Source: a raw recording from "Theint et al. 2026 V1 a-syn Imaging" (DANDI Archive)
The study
Lewy body dementias involve alpha-synuclein aggregates in cortical neurons and impaired visual perception. The authors inject primary visual cortex (V1) of Thy1-jRGECO1a mice with alpha-synuclein pre-formed fibrils, which seed aggregates, or a control solution, and image the awake mice through a cranial window over the following months.

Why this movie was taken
It is one of many recordings made to measure spontaneous and visually evoked activity. This one is 3 months after injection, in upper layers of V1 of an awake, head-fixed mouse; the file does not say which injection it got. Left: jRGECO1a fluorescence, brighter when neurons and their processes fire; it does not report aggregates. Right: same field, dF/F against each pixel's 30th percentile, black 0% to white +61%; faint flickering grain is photon noise. By protocol, gratings in one of 8 directions were shown to the opposite eye for 1 s, then 3 s of gray; onset times and directions are not in the file. Imaged at 10 Hz, 4 raw frames averaged (0.4 s per frame), 0 to 59.6 s, an excerpt of a longer recording. Pixels 1.1 µm. Rigidly aligned in plane; motion in depth remains. Smoothing and averaging hide fast or dim signals.

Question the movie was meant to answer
Which neurons or processes in this field change in brightness while gratings are shown, when, and how strongly?

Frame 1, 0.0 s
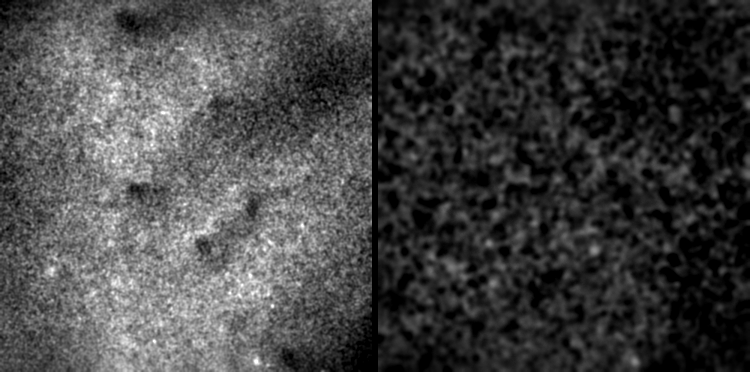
The field is upper-layer V1 neuropil: a felt of dendrites, axons and their synaptic swellings, lit by jRGECO1a, which Thy1 drives mainly in excitatory pyramidal neurons. When a neurite fires or receives strong input, voltage-gated channels and NMDA receptors admit calcium. Calcium-bound calmodulin then brightens the sensor within about a tenth of a second, and the signal fades over several tenths as calcium is pumped out. Many mouse V1 neurons prefer particular grating directions, so a 1 s grating should drive some processes and leave others quiet, on top of spontaneous and arousal-linked activity. Fibril-seeded alpha-synuclein could disturb this by altering presynaptic release or excitability, but this mouse's injection is unknown and aggregates are invisible here.

At this moment the tissue is near rest. The raw fluorescence is diffuse, with scattered bright points that are probably boutons or dendrites cut in cross-section, and few if any clear cell bodies, so the plane probably lies in a neurite-rich layer. The dark gaps and broad shaded band are probably blood vessels, which exclude the sensor or shadow tissue below. The dF/F shows only low grain and a few faint micrometre-scale spots, too weak in a single frame to call active processes.

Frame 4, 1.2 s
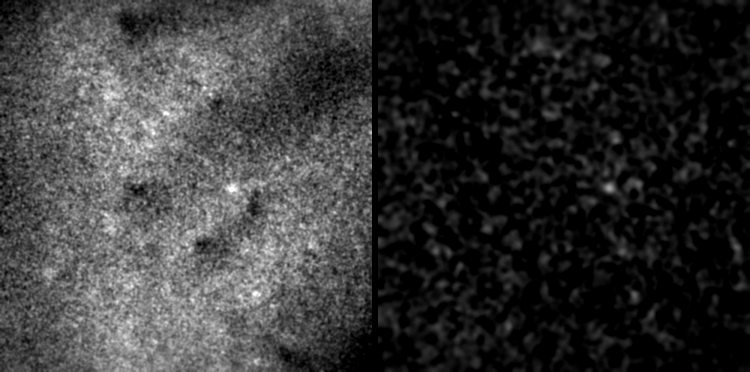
The neuropil brightens as a whole for about a second, and a few small neurites or synaptic swellings fire separate calcium transients on top of it. The diffuse signal rises by 0.4 s, to about 12% above its low-activity level, and is back there by 1.2 s. One compact site in the lower part of the field lights up with it at 0.4 s, stays bright at 0.8 s and has nearly gone from the dF/F by 1.2 s, though a trace remains in the raw fluorescence. That suggests a short burst of spikes or local input, followed by calcium extrusion and the sensor's own decay. A weaker site to its left follows a similar course, while another, between the vessels, brightens only at 1.2 s.

The late site probably belongs to a different parent neuron from the first two. The sites are probably boutons, or dendrites crossing the plane. A field-wide rise lasting about as long as a 1 s grating could be shared visual input to many fine processes, but arousal or tissue motion is also possible from one event. Without onset times, a grating response cannot yet be separated from spontaneous firing.

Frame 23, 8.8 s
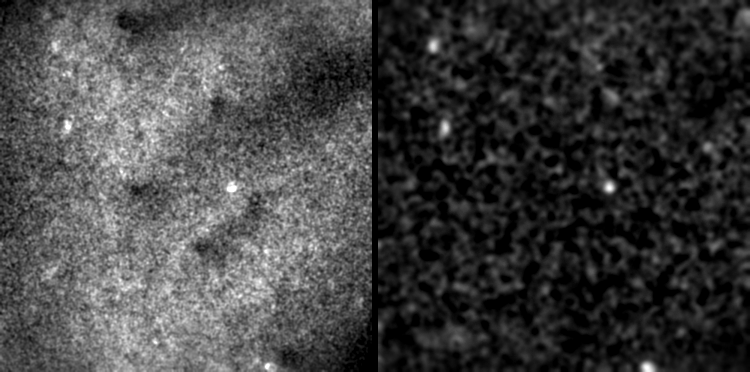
A scattered set of neurites or boutons brightens together, falls quiet and brightens together again, each time as the whole neuropil rises, so activity here is not only the staggered, independent firing seen at first. The neuropil jumps at 4.4 s and again at 8.4 s, 4.0 and 8.0 s after the 0.4 s rise. With the first jump a right-edge site, a bottom-edge site, a between-vessel site and one in the lower field light up, and by 4.8 s two sites on the left join them, several near the top of the dF/F scale. These sites are dim by 6.0 s, when calcium has been cleared. At 8.8 s the left pair, the bottom site and the between-vessel site are bright again; the last is now stronger, while the right-edge site is weak.

The 4 s spacing is that of the grating cycle, and the neuropil and the sites share it, so visual drive is now the likelier cause. A partly different membership in successive cycles is what neurons with different preferred directions would give, since each cycle may show a new direction. Arousal rhythm remains possible with so few cycles. A second, looser set, beside the vessels and at the lower left, fires at 1.6 s, late in the first cycle, and probably belongs to other neurons.

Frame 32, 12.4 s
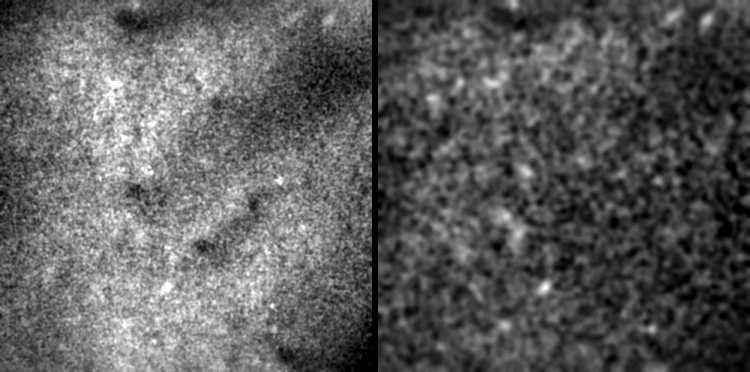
The group of neurites or boutons active at 8.8 s falls quiet, and a different set takes over between two field-wide rises. The lower of the left pair and the bottom-edge site are strongest at 9.2 s; most of the group is dim by 9.6 s and none stands out at 10.0 s, as expected if firing stopped and calcium was extruded. From 10.4 s, other sites brighten near the upper right corner, at the upper left and below the vessels. The upper-left site dims at 11.2 s while one beside the left-hand vessel is active, then becomes the brightest at 12.0 s. This alternation suggests separate parent neurons. The set starts about 2 s after the 8.4 s rise, so if that rise marks a grating, these processes fire during the gray screen, either spontaneously or in response to the grating's end.

At 12.4 s the neuropil brightens broadly, to about 16% above its low-activity level and most in the upper and left field, while the upper-left site fades. This comes 4.0 s after the previous rise, which favours visual input summed over many fine processes. The 8.8 s group does not return with it, and gratings of different directions could recruit different sets.

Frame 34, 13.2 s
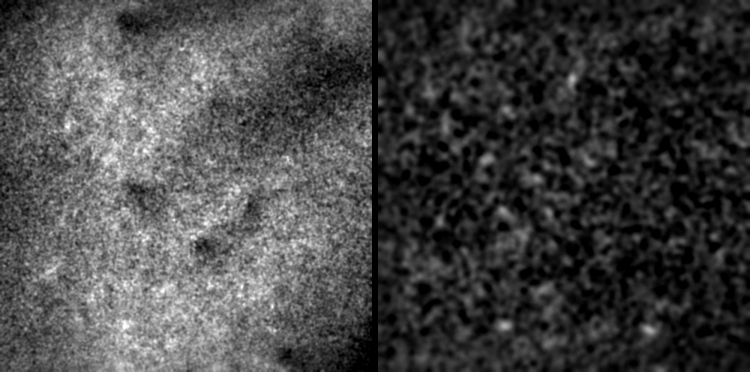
The broad neuropil brightening carries a brief flash from a few neurites or boutons and ends by 13.2 s. At 12.8 s one site just left of the left-hand vessel and another above and left of the between-vessel site reach near the top of the dF/F scale, while the compact site below the vessels fades. By 13.2 s both flashes are nearly gone, the diffuse signal is well below its 12.4 s level, and only weak spots remain, including two in the lower field.

Neither flashing site belongs to the group active at 8.8 s: the left pair, the bottom-edge site and the between-vessel site itself stay quiet. A neuropil rise at the 4 s interval with a new set of processes is what a grating of another direction would produce in neurons that prefer it, though directions are unknown.

Loss of the flashes within 0.4 s fits ordinary calcium clearance, because the half-decay of this sensor in V1 cell bodies of other Thy1-jRGECO1a mice is 0.11 to 0.18 s (PMC6181368).

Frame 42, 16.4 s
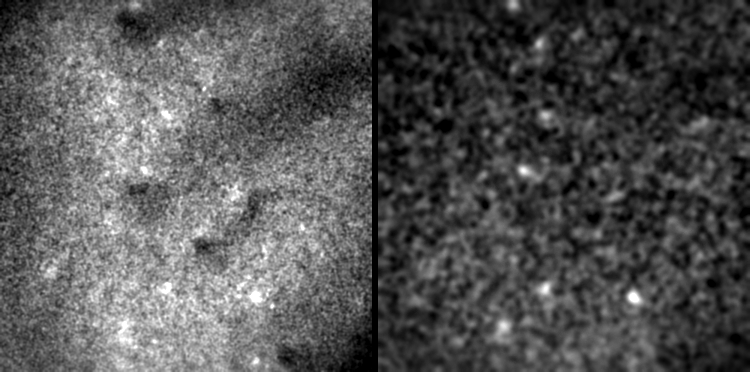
A set of small neurites or boutons fires between two field-wide rises, then goes quiet as a different set appears with the next rise. After one brief flash beside the left-hand vessel at 13.6 s, a site in the upper right corner is bright from 14.0 s and one at the upper left reaches the top of the dF/F scale by 14.4 s. The corner site holds through 15.2 s, suggesting sustained spiking or repeated input, while a site at the left-hand vessel climbs to its peak at 15.2 s, joined by one in the lower right.

The corner and upper-left sites also fired from 10.4 s, four seconds earlier and again about 2 s after a neuropil rise. Their recurrence at the grating interval, but in what would be the gray period, suggests a response to grating offset or a release from suppression, though two cycles are few.

These sites dim by 16.0 s. At 16.4 s the neuropil rises again and the lower-right site is bright with one in the lower field and one farther left, all three of which were active in the 0.4 s rise, 16 s or four cycles earlier. If directions follow in a fixed order of 45 degree steps, that is the same orientation moving the opposite way.

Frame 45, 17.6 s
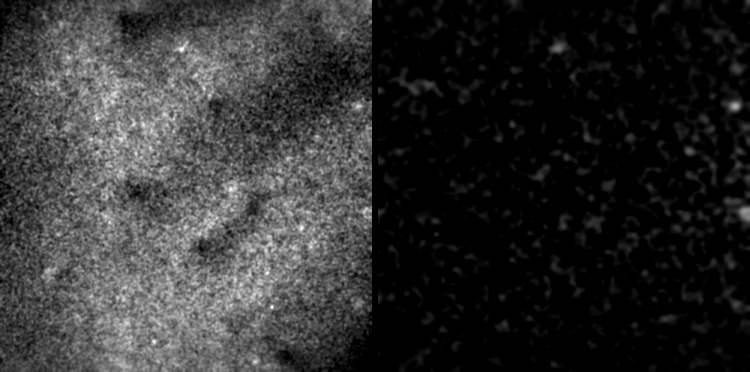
The small neurites or boutons active at 16.4 s fall quiet one by one as the field-wide response ends. The lower-right site stays near the top of the dF/F scale through 16.8 s and is weak by 17.2 s. The site beside the left-hand vessel and two in the lower field fade too, consistent with firing stopping and calcium being extruded at different times. A site near the right edge brightens sharply at 17.2 s, probably a separate parent neuron, and has dimmed by 17.6 s.

At 17.6 s nearly the whole field, neuropil included, drops about 4% below its baseline, after 1.2 s of raised signal. The baseline already contains some ongoing activity, so withdrawal of visual input or suppression after a grating could lower it, and the sensor is fast enough for such a fall. The vessels and fine texture keep their form, so a large depth shift is unlikely, though a small optical or movement effect cannot be excluded. The short process appearing at the top stands out against this dimming and is probably firing.

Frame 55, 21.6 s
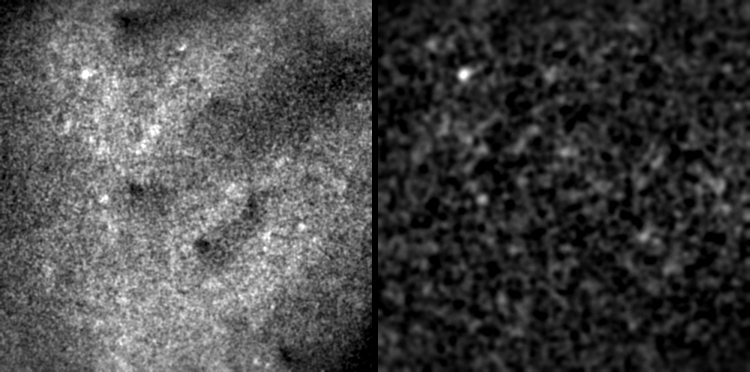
The neuropil returns to about its baseline by 18.8 s, and different neurites or boutons fire before and during the next field-wide rise. At 18.0 s the process at the top, one right of the vessels and one at the right edge are strongly active while the neuropil is near baseline, so these are local transients. At 18.8 s several sites in the upper left half brighten together, the top process still among them, and are weak by 19.6 s.

At 20.4 s the neuropil rises again and another set is active, on the left, between the vessels, in the lower field and at the bottom edge. The lower sites fade by 20.8 s while the left and between-vessel sites persist, suggesting longer firing or input there. The left, between-vessel and lower-field sites are those of 4.4 to 4.8 s, four cycles earlier, and most of them fired at 8.8 s too, but not in the rises at 12.4 and 16.4 s. Returning at the 4 s phase yet skipping cycles is what orientation-selective visual drive would give.

By 21.6 s that set is quiet and one upper-left site fires strongly almost alone, probably a branch of another neuron.

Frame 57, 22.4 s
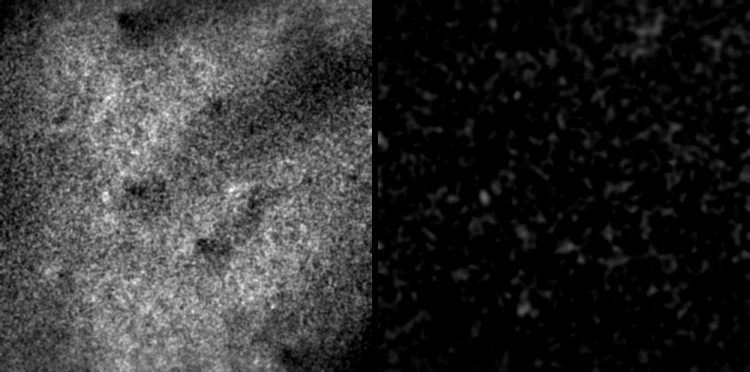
One small neurite or bouton fires briefly, and the neuropil then sinks below baseline. At 22.0 s a site at the lower end of the vessel right of centre reaches the top of the dF/F scale, while the upper-left site bright at 21.6 s has gone. The flash is more likely a real calcium transient than a new structure entering the plane, because the vessels and the texture around it are unchanged. The upper-left loss within 0.4 s is compatible with this fast sensor if spiking stopped abruptly.

By 22.4 s the neuropil is about 3% below baseline nearly everywhere, roughly 2 s after the 20.4 s rise began. Such a trough between rises could reflect reduced input or suppression during the gray screen, or absorption by an increased blood volume. The uniform dimming leaves tissue form intact, so it is weak evidence for a depth shift, but it is also not proof that every process fell silent. The site beside the left-hand vessel stays weakly visible throughout, perhaps because it is still active.

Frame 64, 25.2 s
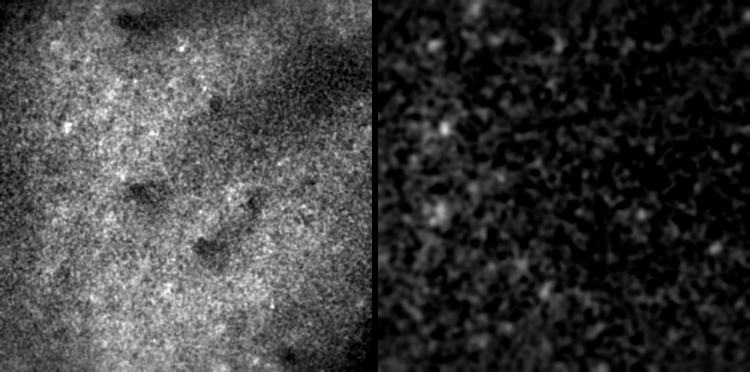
A single small neurite or bouton in the lower left field fires first, and a left-sided group then joins a brief, field-wide rise. The neuropil is back near baseline by 22.8 s. The lower-left site reaches the top of the dF/F scale at 23.2 s and is bright again at 24.0 s after dimming with its surroundings at 23.6 s. This suggests repeated spiking or input in one process. It is quiet by 24.4 s.

At 24.8 s the neuropil brightens broadly, again on the 4 s schedule, and sites just above the left-hand vessel and farther left peak together. By 25.2 s the diffuse signal and the above-vessel site have faded, but two left-hand sites persist more weakly, suggesting longer firing or slower calcium clearance.

The farther-left site is the lower member of the pair that fired at 4.8, 8.8 and 20.4 to 20.8 s, and this return is 16 s after 8.8 s. It has been active in the second, third, sixth and seventh rises and quiet in the fourth and fifth. That spacing fits an orientation-selective process seeing opposite directions four cycles apart, although the order of directions is not known. The above-vessel site resembles the one that peaked at 15.2 s, in a gray interval, so not every process follows this pattern.

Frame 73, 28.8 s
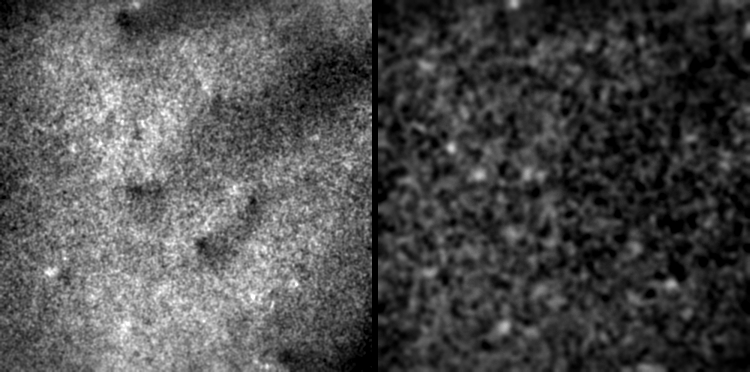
The active neurites hand over from the left-hand group to sites near the top, and then to a new set in the next field-wide rise. The left group is quiet by 25.6 s. At 26.4 s a site in the upper right corner and one near the top peak. A faint strand joins the top site to a weaker one below it, so both probably lie on one axon or dendrite. The corner persists through 26.8 s; by 27.2 s only traces remain there and beside the left-hand vessel, consistent with calcium clearance. A site left of the vessel then peaks at 27.6 s and is weak by 28.0 s.

The corner site also fired around 10.4 and 14.4 s. All three bouts began about 2 s after a rise, in the interval between gratings if the rises mark them, so it may respond to grating offset or be released from suppression.

The neuropil climbs from 28.0 s to about 10% above baseline at 28.8 s. At 28.4 s a site just left of the left-hand vessel and the lower-right site reach the top of the scale. The left-vessel site was last strong at 12.8 s, four cycles earlier, which supports orientation-selective drive in a second group.

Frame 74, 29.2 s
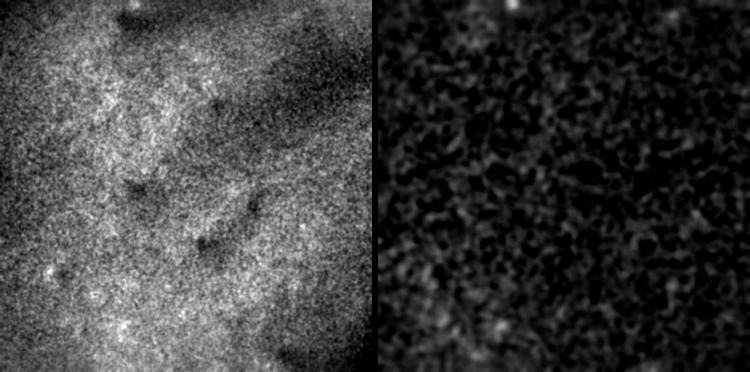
The rise that reached its height at 28.8 s ends within one frame, and most of the small neurites or boutons that joined it go quiet. The sites left of the vessel, just above it and right of it have all lost their signal by 29.2 s, and the neuropil falls to about 3% above baseline. Calcium clearance can account for this, because the half-decay of the sensor in V1 cell bodies of other Thy1-jRGECO1a mice is 0.11 to 0.18 s (PMC6181368), and a collapse about a second after the rise is what the end of a 1 s grating would produce.

The loss is uneven. A site at the top edge stays bright, one in the lower field persists more weakly, and the lower-left neuropil keeps some signal. Those processes may still be firing or clearing calcium more slowly. The vessels and texture do not change, so tissue tilt is not needed to explain the pattern.

The 24.8 s rise also faded within one frame. The repeat after 4 s adds another cycle to the regular field-wide rhythm and favours shared visual drive over irregular movement.

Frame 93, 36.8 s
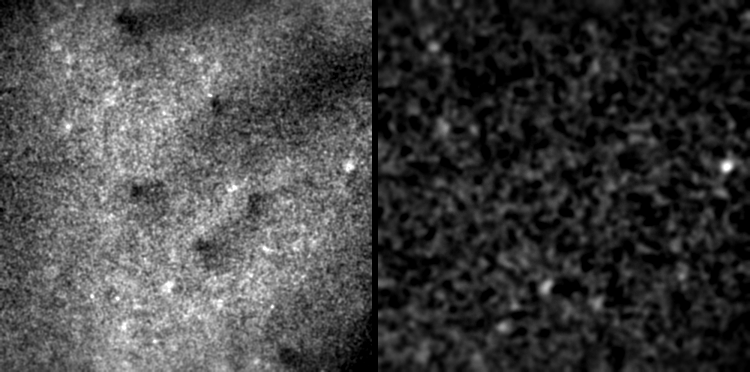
The neuropil sinks below baseline, rebounds at the next cycles, and different neurites or boutons fire at each stage. At 30.0 s the field is about 9% below baseline, yet the upper right corner and a near-top site stand out, so some processes are active while the rest dims. At 31.6 s one lower-left site is bright. The neuropil dips again at 32.0 s and jumps to 9% above baseline at 32.4 s; by 32.8 s a lower-field neighbour is bright with several upper and central sites.

By 34.4 s this group is mostly quiet, and the corner is active again, in the gap between rises as before, beside a near-top site. That near-top site lies to the right of the one active at 26.4 s and is probably a different process; it fires again by 36.0 s.

At 36.4 to 36.8 s the neuropil rises once more and the right-edge site dominates, with weaker signals in the left pair and the lower field. The same right-edge site led the rise at 4.4 to 4.8 s, exactly 32 s or eight cycles earlier, and was silent or weak in between. Eight directions at 4 s each take 32 s, so the same direction may have returned. The dips leave vessels and texture unchanged, so depth motion is not evident.

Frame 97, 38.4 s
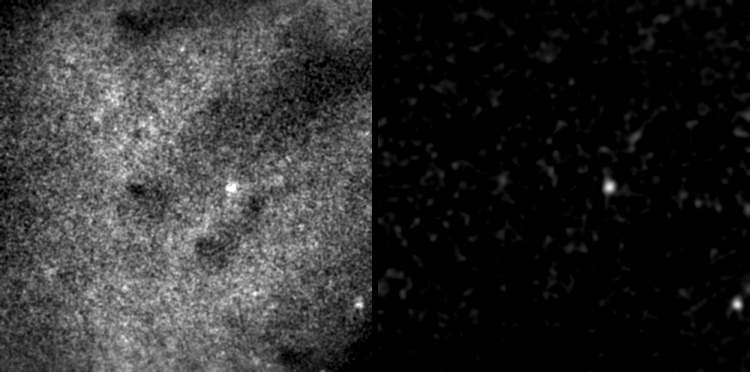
A few small neurites or boutons fire in turn while the field-wide rise ends and the surrounding neuropil fades. The right-edge site weakens at 37.2 s and is gone by 37.6 s, consistent with firing stopping and calcium being extruded, as a lower-right site close to the edge takes over. The lower-field site also fades. The lower-right signal disappears at 38.0 s but is strong again at 38.4 s, so its process probably fired again.

The between-vessel site brightens at 38.0 s and is strongest at 38.4 s, when the neuropil is about 6% below baseline. Its rise against the general dimming makes local firing likely. The dimming is nearly uniform and comes about 2 s after the 36.4 s rise, as at 22.4 and 30.0 s, which suggests a recurring trough after the response more than a chance movement.

The between-vessel site now peaks about 1.5 s later in the 4 s cycle than at 4.4, 8.8 or 20.4 s. It therefore also fires outside the usual response window, either spontaneously or late after a grating, and visual timing does not explain all of its activity.

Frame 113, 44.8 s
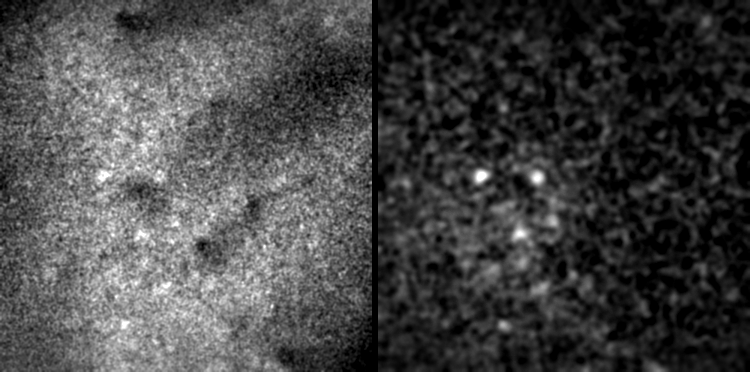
The neuropil falls to a deep low, an earlier group of neurites or boutons then returns together, and after a quiet spell a different group around the left-hand vessel becomes active. At 39.2 s the whole field is about 14% below baseline and little stands out. The low lies outside the usual cycle timing and its cause is unknown; arousal, movement or blood absorption could contribute.

The between-vessel site is bright at 40.4 s. By 40.8 s the left pair and the bottom-edge site light up with a lower-left site, and at 41.2 s the lower-left-pair member, the between-vessel site and the bottom edge are at or near the top of the dF/F scale. They are quiet by 42.4 s. This is the 8.4 to 9.2 s group, back 32 s later, as expected if a sequence of eight directions has come round again.

At 44.8 s two sites flanking the left-hand vessel and one below it brighten strongly, with raised neuropil around them and less change in the right half. The left flanking site was also strong in the rises at 12.8 and 28.4 s, 32 and 16 s earlier. Two groups with different cycles, each returning on schedule, strongly favour orientation-selective visual drive.

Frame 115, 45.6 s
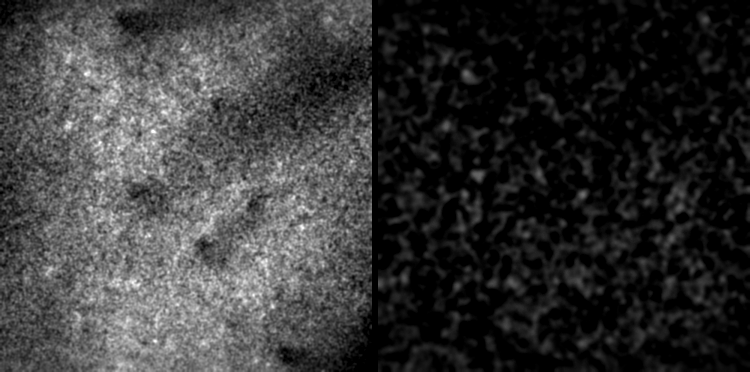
The local group around the left-hand vessel switches off unevenly as the field-wide response ends. At 45.2 s the site left of the vessel is still near the top of the dF/F scale, while its partner on the other side and the site below have faded to weak signals. The neuropil is still raised and now more even across the field, so a general loss of signal cannot explain this. Longer spiking or input in the left process, with calcium already being extruded from the others, is plausible. A separate small neurite or bouton in the lower field brightens at 45.2 s, probably from another neuron.

By 45.6 s all of these sites are nearly gone and the neuropil is back at about baseline. That is about a second after the rise began and within what this fast sensor can follow once firing stops. The vessel shadows and texture keep their form, so tissue motion is not needed. The end of a grating is the simplest common cause, although the exact moment each process stopped firing lies within one frame.

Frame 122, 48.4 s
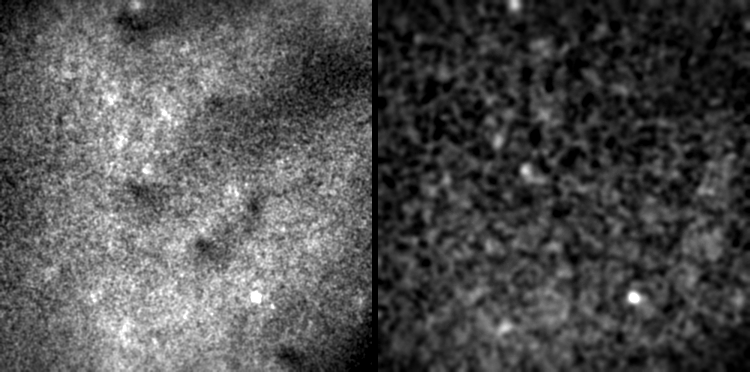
The neuropil passes through a trough between gratings, and several small neurites or boutons then fire together in the next rise. From 46.0 to 46.4 s the whole field is about 6 to 8% below baseline, roughly 1.5 to 2 s after the last rise began, a place in the cycle where troughs have recurred. Reduced drive or suppression in the gray period is plausible, though an optical contribution cannot be excluded. The diffuse signal recovers to baseline from 47.2 to 48.0 s, apart from a brief signal at the very edge of the upper right corner at 47.6 s, a neighbour of the main corner site.

At 48.4 s the neuropil jumps to about 11% above baseline and a compact lower-right site reaches the top of the dF/F scale within one frame. A fine bright point beside it, already visible at 45.6 s, changes much less, which favours a real calcium transient. Weaker sites appear above the left-hand vessel, in the lower field and at the top edge.

The lower-right, above-vessel, lower-field and top-edge sites are those of the 16.4 s rise, 32 s earlier. This is a third group returning after eight cycles, and it makes repeated presentation of the same direction the most likely explanation.

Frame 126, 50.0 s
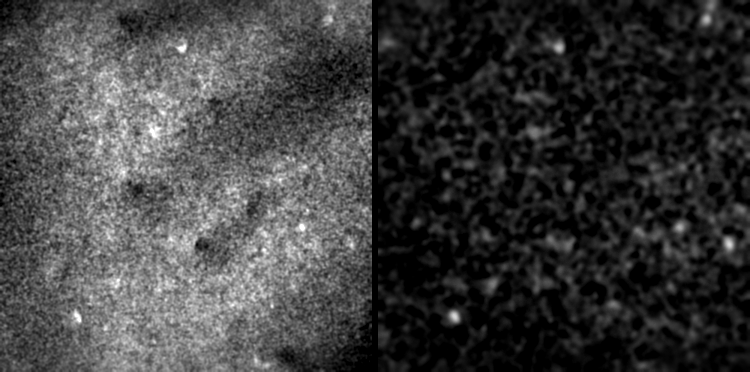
One small neurite or bouton at the lower right fires for about a second, then activity passes to other processes. Its signal is lower at 48.8 s, when the neuropil dips too, and is at the top of the dF/F scale again at 49.2 s, when the neuropil returns to about 10% above baseline. That fits sustained spiking or input through the grating; because site and neuropil dip together, shared input or a brief optical change could cause the dip. By 49.6 s it is nearly gone, while the fine bright point beside it remains, which favours real calcium clearance.

At 49.6 s a lower-left site and one near the top are bright, then weaken by 50.0 s as the upper right corner and a right-edge site appear. The near-top site is the one active at 18.0 s, 32 s earlier, and at 26.4 s, and it again fires just as the field-wide response ends. It may be a late or offset response. The corner once more appears about 2 s into the cycle, as in its earlier bouts, which fits firing in the gray interval. The near-top site of 34.4 s was a different process, so the two are not a fixed pair.

At 50.0 s the neuropil is close to baseline.

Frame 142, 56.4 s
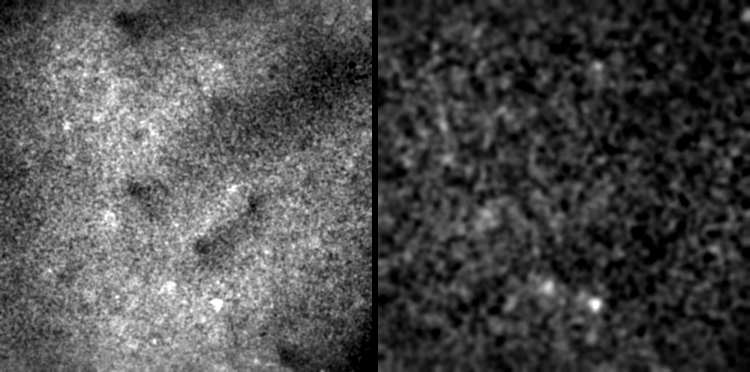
The neuropil troughs, two field-wide rises follow, and each brings its own set of neurites or boutons. At 50.4 s the field is about 9% below baseline, about 2 s after the last rise. A bottom-edge site then fires from 51.2 to 52.0 s, strong even as most neuropil dims, so it probably carries prolonged spiking during the gray period.

At 52.4 s the between-vessel site flashes, and at 52.8 s the neuropil reaches about 10% above baseline with the left pair, lower-field sites and a second bottom-edge site just beside the first. The left, between-vessel and lower-field sites were active together at 20.4 to 20.8 s, 32 s earlier. At 54.8 s the upper right corner and an upper-left site are strong in the gap between rises, and at 55.2 s one at the upper end of the vessel right of centre joins.

At 56.4 s the neuropil rises again, most on the left and centre, with two bright lower-field sites, one also active at 53.2 s. Rises have now come at nearly every 4 s cycle since the first, including those with few bright sites, so a response to each grating is strongly favoured for the diffuse signal. The vessels keep the same form through rises and troughs.

